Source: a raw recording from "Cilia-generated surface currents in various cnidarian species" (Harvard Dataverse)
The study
Live cnidarians of many groups (corals, anemones, corallimorpharians, zoanthids, octocorals, hydrozoans, jellyfish and others) were filmed after a concentrated suspension of fluorescent beads was applied, to trace any water movement along the body surface. There are usually three specimens or colonies per species, with no recorded treatments or controls.

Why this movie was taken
It is one recording of the survey, Aiptasiogeton sp. specimen #3, a sea anemone (solitary polyp with tentacles around an oral disc). Beads are 63-75 µm: bright dots, clumps or clouds, and discs when out of focus. Glow enlarges them. Magnified colour video under red fluorescence lighting; cilia are not labelled and no tissue stain is recorded. One view, orientation unknown; the round black border is the edge of the optics. 221 frames, 0.1001 s apart, 0.0 to 22.0 s (one frame in 3 kept, shrunk 1.50x, dark margins cropped). Scale and time of bead application are not recorded. Beads can also move by sinking, leftover flow or the animal's movements, and can stick in mucus; whole-view shifts and focus or brightness changes can come from the camera or operator.

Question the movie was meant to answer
Do beads move along the surface of this anemone, and if so where, in which direction and how fast?

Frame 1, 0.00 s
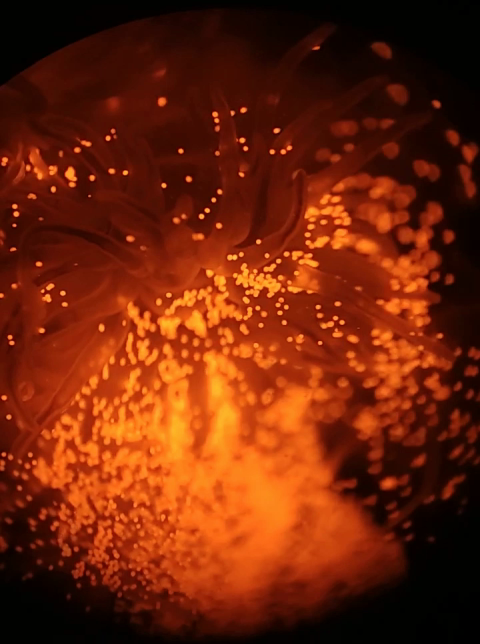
This anemone is a solitary polyp: a ring of hollow tentacles surrounds an oral disc with the mouth at its centre, and one continuous epidermis covers them. In other sea anemones those epidermal cells carry cilia, interspersed with mucus-secreting gland cells and stinging cnidocytes. Cilia beating in coordination can drag a thin layer of water and mucus along the surface, carrying food toward the mouth or sediment out along the tentacles to be shed. Muscle can also move particles, by bending tentacles or reshaping the disc. The beads test whether such ciliary transport exists here, and in which direction it runs; at 63-75 µm they are far larger than a cilium, and heavy enough to sink.

The polyp is open, its tentacles extended and fanning out from a pale central region that is probably the oral disc, with no sign of the full withdrawal that strong irritation provokes. Its bead load is lopsided: a dense cloud and many separate beads cover one sector, and sharp beads cluster near the tentacle bases there, while the opposite tentacles carry only scattered ones. That probably reflects where the suspension was released. Blurred beads beyond the tentacles lie at other depths, perhaps still suspended. A single frame cannot yet separate transport from settling or sticking.

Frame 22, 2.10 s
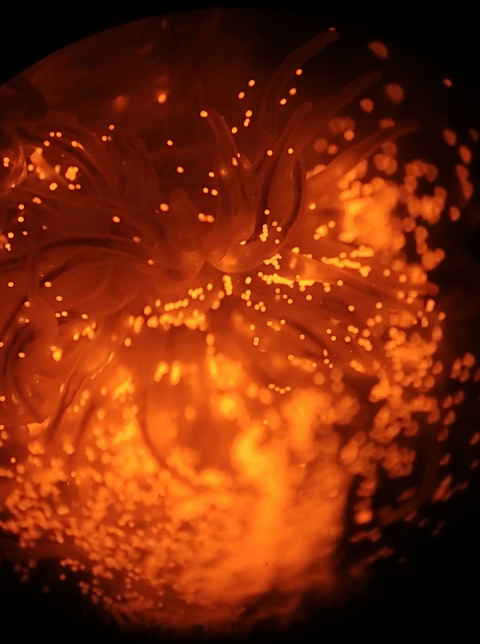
Beads already move outward around most of the anemone's crown, away from the disc and along the tentacles. Columns of beads slide off the disc margin onto the tentacles of the loaded sector, opening bare tissue behind them within two seconds; on the flank and on the less loaded side, beads head tipward too. Most tracked beads move this way, typically at about two bead widths per second, the fastest at four or five. Courses that diverge from the disc in different sectors fit epidermal cilia beating toward the tips better than one sideways current, although flow left over from bead application could still contribute.

Muscle acts as well: several tentacles bend, and one opposite the bead cloud curls at its tip, probably by epitheliomuscular contraction against fluid-filled tentacles. Beads around the flanking tentacle bases end in short rows along tentacles, perhaps dropping into the grooves between them.

Beyond the tentacles, the dense cloud's outer edge retreats mostly in the first 1.4 s, then slows, while neighbouring out-of-focus clumps drift sideways around the crown. Distant beads hold position, so this is not a camera shift. That slackening drift probably is leftover flow or water stirred by tentacles.

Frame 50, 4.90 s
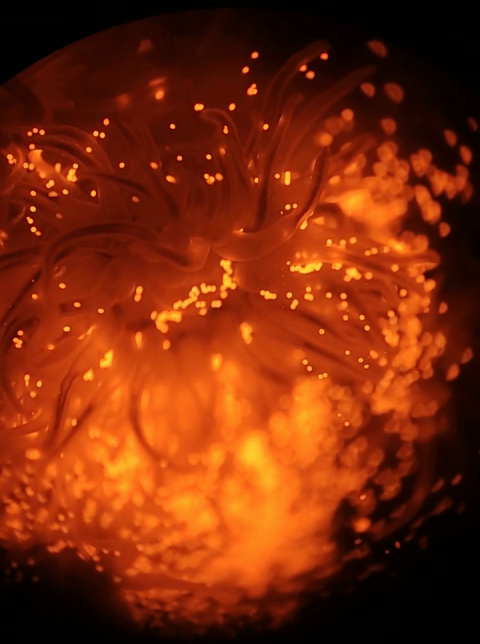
Beads keep travelling outward along the anemone's tentacles, and without slackening on the flank bordering the dense cloud, which favours ciliary transport over decaying leftover flow. There rows and single beads shift toward the tips while one nearby tip stays almost still, so tentacle bending alone does not carry them. They move steadily, mostly at two to three bead widths per second and at up to four or five. Sharp beads along the extended tentacles to either side of that sector also advance tipward, each along its own radial course, which argues against one sideways current. Probably epidermal cilia beat toward the tips, a direction that in other anemones clears sediment. Outward flow of water, or beads sliding down sloping tentacles, could do the same.

Nearer the disc, beads move less and gather into a tighter string along the tentacle bases, perhaps bound by mucus. The denser cloud mostly blurs, partly from focus, so its flow is unclear.

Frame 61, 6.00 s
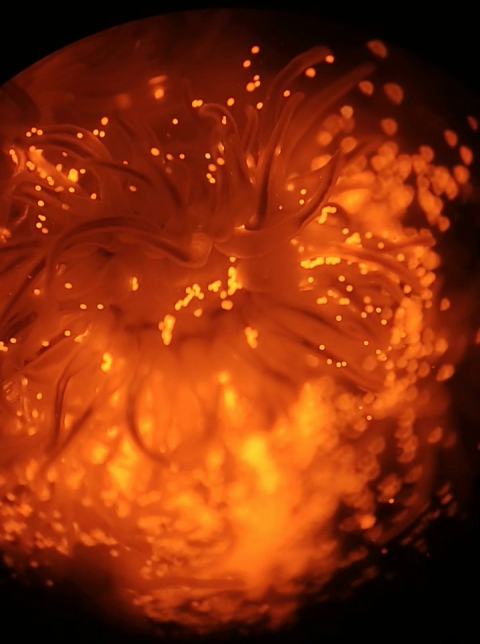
The anemone keeps moving beads outward, and the case for ciliary clearing strengthens. A short row beside the disc advances steadily onto the neighbouring tentacles and blurs as it goes, leaving the pale surface behind it clearer. A lone bead climbs an upright tentacle on a different radial course. The row covers roughly six bead widths per second, about twice the usual pace on this flank. The upright tentacle bends little, and out-of-focus beads beyond it barely move, which argues against muscle, camera shift or one shared current. Beating epidermal cilia probably drive this, although radially spreading water could too.

Transport is uneven. A compact clump along one tentacle creeps forward much more slowly, while a bead at another tentacle's tip mostly follows the tip's own movement. Mucus may bind or hold these beads. The string near the tentacle bases splits: its outer end separates as a compact clump and edges toward the tentacles while the rest stays behind, so slow clearing reaches there too. The dense cloud changes little.

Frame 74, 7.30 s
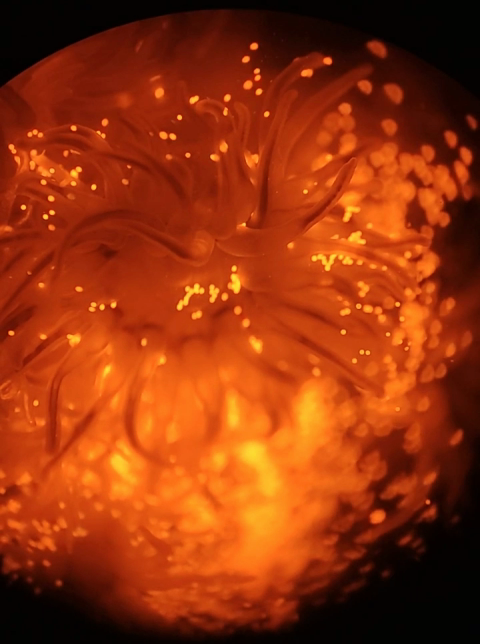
The anemone is now clearing its disc margin. The compact clump that separated from the end of the bead string slides off the disc onto the adjacent tentacle bases, moving about six bead widths, and splits in two there, its parts taking different courses. A bead pair crosses otherwise bare disc outward over a similar distance, while single beads peel off the string's other side toward different tentacles. These diverging paths away from the mouth, without matching disc deformation, best fit epidermal cilia beating outward. The rest of the string hardly moves, probably held by mucus or by its mass.

The tentacles flanking the dense cloud tell a different story. Sharp beads there drift together at a steady pace, some crossing tentacles obliquely, and beads beyond the crown move the same way. This weakens my earlier claim of purely radial courses: water above the tentacles probably carries many of these beads. Whether cilia drive that water or it is residual flow remains open.

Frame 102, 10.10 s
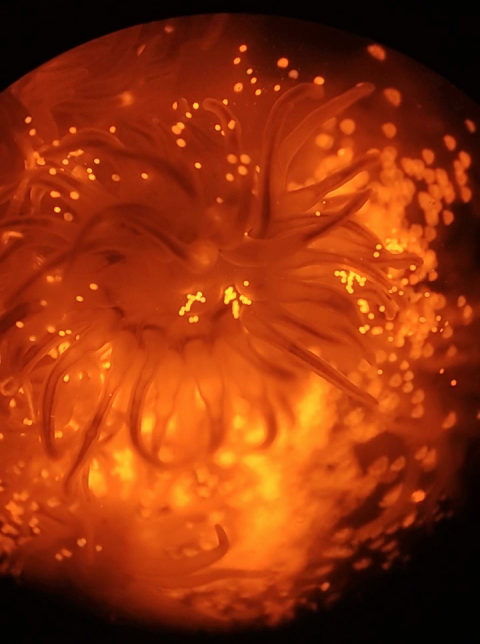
The anemone keeps moving material outward, but more slowly, and two layers of motion are becoming distinguishable. On the disc, the bead string parts. The half nearer the dense cloud stays put, while the other half contracts into a compact clump and edges toward the tentacle bases. Probably mucus binds each half while cilia tug unequally. The clump that slid off the disc earlier fades into blur among the tentacle bases, most likely because it left the focal plane, so its end point is unknown.

On the flanking tentacles, a branched cluster creeps tipward about four bead widths, and others gather near the tips, although the typical pace there falls to under one bead width per second. These tentacles also swing, so muscle contributes here. Past a nearly still tip, one small bead still travels away at a steady three to four bead widths per second, while a blurred neighbour barely drifts. Such sustained, layered flow favours a persistent local current over decaying leftover motion, though it does not prove a ciliary source.

On the side away from the cloud, beads stop advancing and many drift slowly back toward the disc, some blurring as they do, so outward movement is no longer general. Meanwhile, a tentacle rises and curls through the cloud, presumably by muscle, and clear water opens at the cloud's flank.

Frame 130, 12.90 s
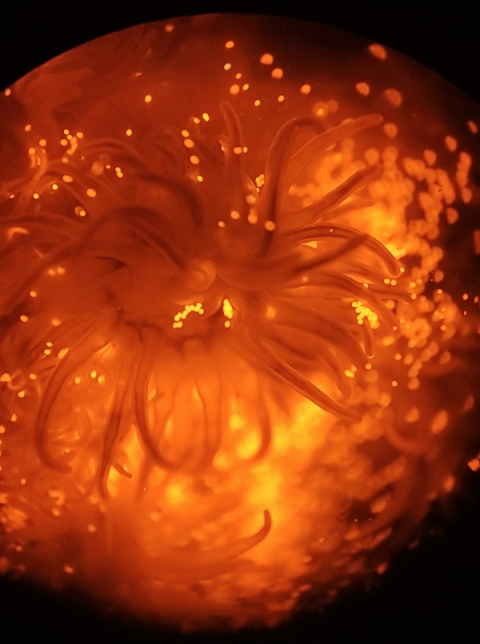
The anemone now shifts its body, not just single tentacles, while clearing continues. The disc, the rounded end of a tentacle that probably lies across its centre, and the tentacles beyond swing toward the dense cloud, while distant beads outside the crown hold still, so muscle and not the camera moves them. The branched cluster on the flanking tentacles moves with this swing and becomes more compact, so its displacement says little about cilia.

Transport remains visible elsewhere. A lone bead travels outward along the tentacle bases at about four bead widths per second, independently of the swing. By about 11.5 s a lump that has parted from the disc clump slides outward at a similar pace, slips under the edge of a translucent tentacle base and stalls, still dimly visible through it. The other half of the string mostly shifts with the disc, consistent with mucus holding it.

On the side away from the cloud, several blurred beads drift inward toward the disc, farther than nearby tentacle tips move. General outward movement has ended; sinking, tentacle-stirred water or a return flow could explain this inward drift.

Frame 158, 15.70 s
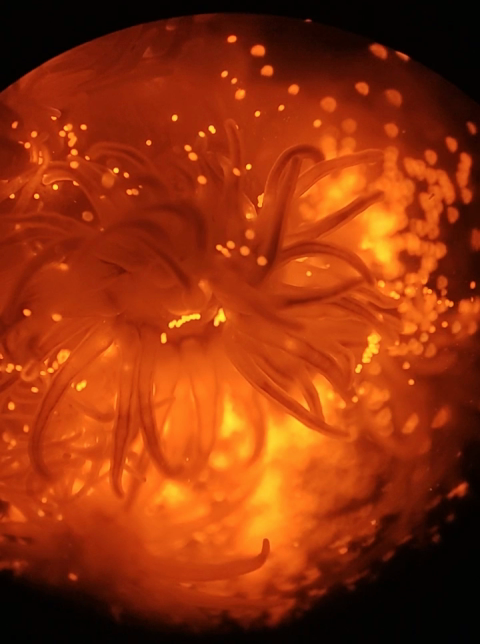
The anemone's crown keeps swinging, and muscle now accounts for much of the bead movement near the disc. Tentacles and the bead groups among their bases shift together across the animal, while beads farther out beside the cloud hold still. Some of these groups therefore approach the disc without needing any surface transport.

Clearing resumes late in this interval. The longer disc string straightens, and at about 15.3 s its end, probably a bead pair, breaks free and slides about two bead widths outward while the rest of the string and the other clump merely shift with the disc. A mucus bond giving way to ciliary pull would fit.

On the flanking tentacles, the compact cluster is drawn out into a narrow strand as the tentacle beside it swings away, leaving the strand at or beyond the tips. The beads stay together while rearranging, which suggests a mucus thread, perhaps partly shed. Just past the tips, one small bead drifts outward at only about one bead width per second.

On the opposite side, a lone bead outside the crown moves steadily inward, about two bead widths per second, past nearly stationary neighbours. That favours an inward water current over tentacle stirring, although sinking remains possible.

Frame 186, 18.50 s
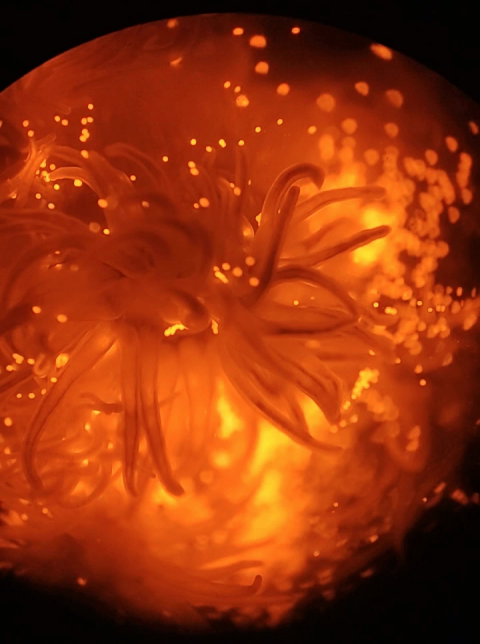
Muscle again dominates. The anemone swings its crown steadily in one direction, with tentacles, disc and bead groups at the tentacle bases moving together, by about two or three bead widths at the disc and six or seven at the flanking tips, while many blurred beads in the outer cloud hold still. Most bead displacement on the animal therefore says little about cilia.

The strand at the flanking tentacle tips follows this swing almost exactly and stays coherent, so my suggestion that it was partly shed looks weaker: mucus probably still tethers it there. Small beads beyond these tips instead drift slowly outward, across the swing and at under one bead width per second, consistent with a weak local current.

Early on, the piece already freed from the disc string slides about four bead widths outward in half a second, onto the tentacle bases, then dims abruptly as it passes beneath or beside a tentacle. This rapid slide, far faster than the swing, fits continued ciliary clearing, though sliding downslope could contribute. The remaining string looks shorter, mainly because the rounded tip of the tentacle lying over the disc bends down onto its end.

On the opposite side, the lone bead keeps moving inward; neighbouring sharp beads and tentacles now move similarly, so tentacle-stirred water regains plausibility.

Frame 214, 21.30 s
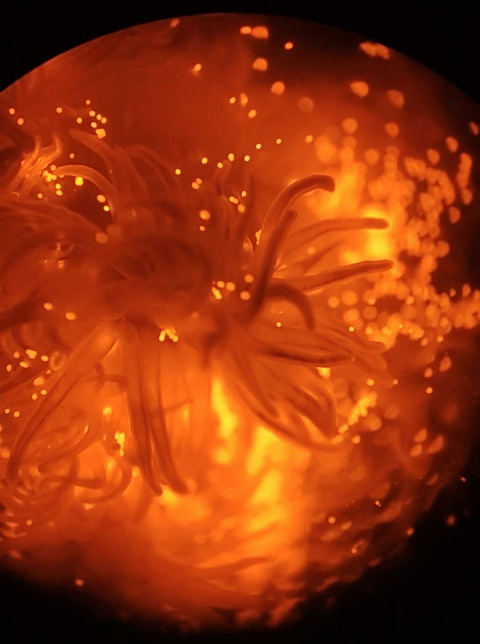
Muscle still dominates. The anemone keeps swinging its crown the same way: tentacles flanking the dense cloud sweep steadily sideways, bead groups at their bases follow more slowly, and much of the outer cloud stays put. One flanking tentacle also curls sharply back toward the disc, probably by uneven contraction along its length.

Small sharp beads beside that tentacle and just beyond neighbouring tips drift with the swing and also inward, at roughly two bead widths per second. Tentacle-stirred water probably carries them. My earlier suggestion of a persistent outward current on this flank now looks too strong. The strand near the tips shortens and blurs but follows the swing, consistent with a mucus tether.

The rounded tip of the tentacle over the disc passes across one disc clump and hides it, so its disappearance is not clearing. The remaining clump loosens slightly but barely advances. The best evidence for outward ciliary transport therefore remains the early outward movement around the crown and the later, episodic slides off the disc margin; ciliary beating itself is still an inference.

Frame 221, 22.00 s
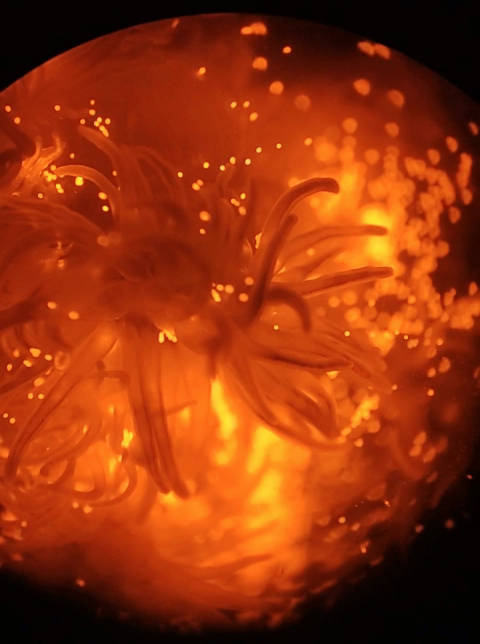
The anemone ends the recording still slowly swinging its crown, with no new clearing visible in these 0.7 s. The tentacles flanking the dense cloud shift by about one bead width while many blurred beads in the outer cloud hold still, so muscle continues to move the animal. The two small sharp beads beside the curled tentacle drift sideways and inward by up to one bead width, much as the nearby tips swing, which still fits tentacle-stirred water. On the opposite side, beads and neighbouring tentacles edge toward the disc together, so this inward motion needs no ciliary current.

The remaining disc clump stays in place and the strand at the flanking tips stays coherent, consistent with mucus holding both. Overall, the anemone's surface transport was outward: around most of the crown for about the first 7 s, then only in brief slides from disc margin to tentacle bases, at several bead widths per second. Cilia are the probable motor, but sliding downslope remains possible.

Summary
The anemone appears to clear its surface with two motors. Muscle bends tentacles and disc, while epidermal cilia probably push mucus and particles outward. At 0.00 s beads load one sector heavily. From the first seconds until about 7 s, beads travel outward around most of the crown, leaving the disc margin clearer, with strings and clumps remaining; on the flank beside the dense cloud the pace does not slacken until then. From 6 to 7.3 s a clump and a bead pair slide off the disc onto tentacle bases, and single beads leave along diverging paths. By 10.10 s the remaining string has parted into two clumps, probably held by mucus, and beads opposite the cloud have begun drifting inward. Smaller pieces slide off at about 10-11.5 s and 15.3-16.4 s, between stalls.

From about 11 s, muscle increasingly dominates: the crown swings, carrying bead groups with it and stirring nearby water, while outer beads stay put. At 22.00 s one small disc clump and a coherent strand near the flanking tentacle tips remain visible; a tentacle tip hides the other clump. The anemone never fully withdraws.

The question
Beads do move along the surface, outward from disc margin to tentacle bases and probably on toward the tips. Around the crown they typically move at about two bead widths per second during the first 7 s, fastest and longest on the flank beside the cloud; pieces leaving the disc slide at about four to eight. If a sharp bead's apparent width is taken as its real size, that is roughly 0.1-0.15 and 0.25-0.5 mm/s; the scale itself is not recorded. The slides at 6.0-7.3, 10-11.5 and 15.3-16.4 s are the best evidence, because the disc moves far less than the beads. The two other specimens of this species also lose most bead clumps from the disc over tens of seconds, although a few beads stay near the mouth. Tipward movement along tentacles is less certain, because water above them also carried beads obliquely. Inward drift opposite the cloud (from about 7.5 s) later matches tentacle movement. After 12.9 s crown swinging masks most transport. Cilia are the probable motor, but downslope sliding and water flow are not excluded.

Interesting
1. The disc string parts, its halves behave differently (7.3-10.1 s), and a piece later breaks free and accelerates outward (15.3 s), while clusters stay coherent as they stretch. Mucus could package particles so that clearance happens in bursts when a strand breaks. Moderately sure. Test: label mucus with a fluorescent lectin and repeat with a mucolytic.

2. General outward movement ends at about 7-8 s, as the crown begins to move more; later the crown swings slowly in one direction without withdrawal. Cilia may slow, few free beads may remain, or bead-triggered muscular shedding or ordinary posture change may take over. Sure of the movements, unsure of the cause. Test: reapply beads during the swing; relax muscle with magnesium chloride, or arrest cilia with sodium orthovanadate as done in a coral (PMC7200650), and see which motion persists.

3. No bead is seen entering the mouth, although beads lie on the disc; the mouth is not clearly visible. The epidermis may treat these beads as waste, but inertness alone does not ensure rejection: other anemones took up 83% of plain plastic pellets and 100% of shrimp-flavoured ones (PMC12998434). Low confidence. Test: offer plain and food-extract-coated beads together and track their directions at high magnification.

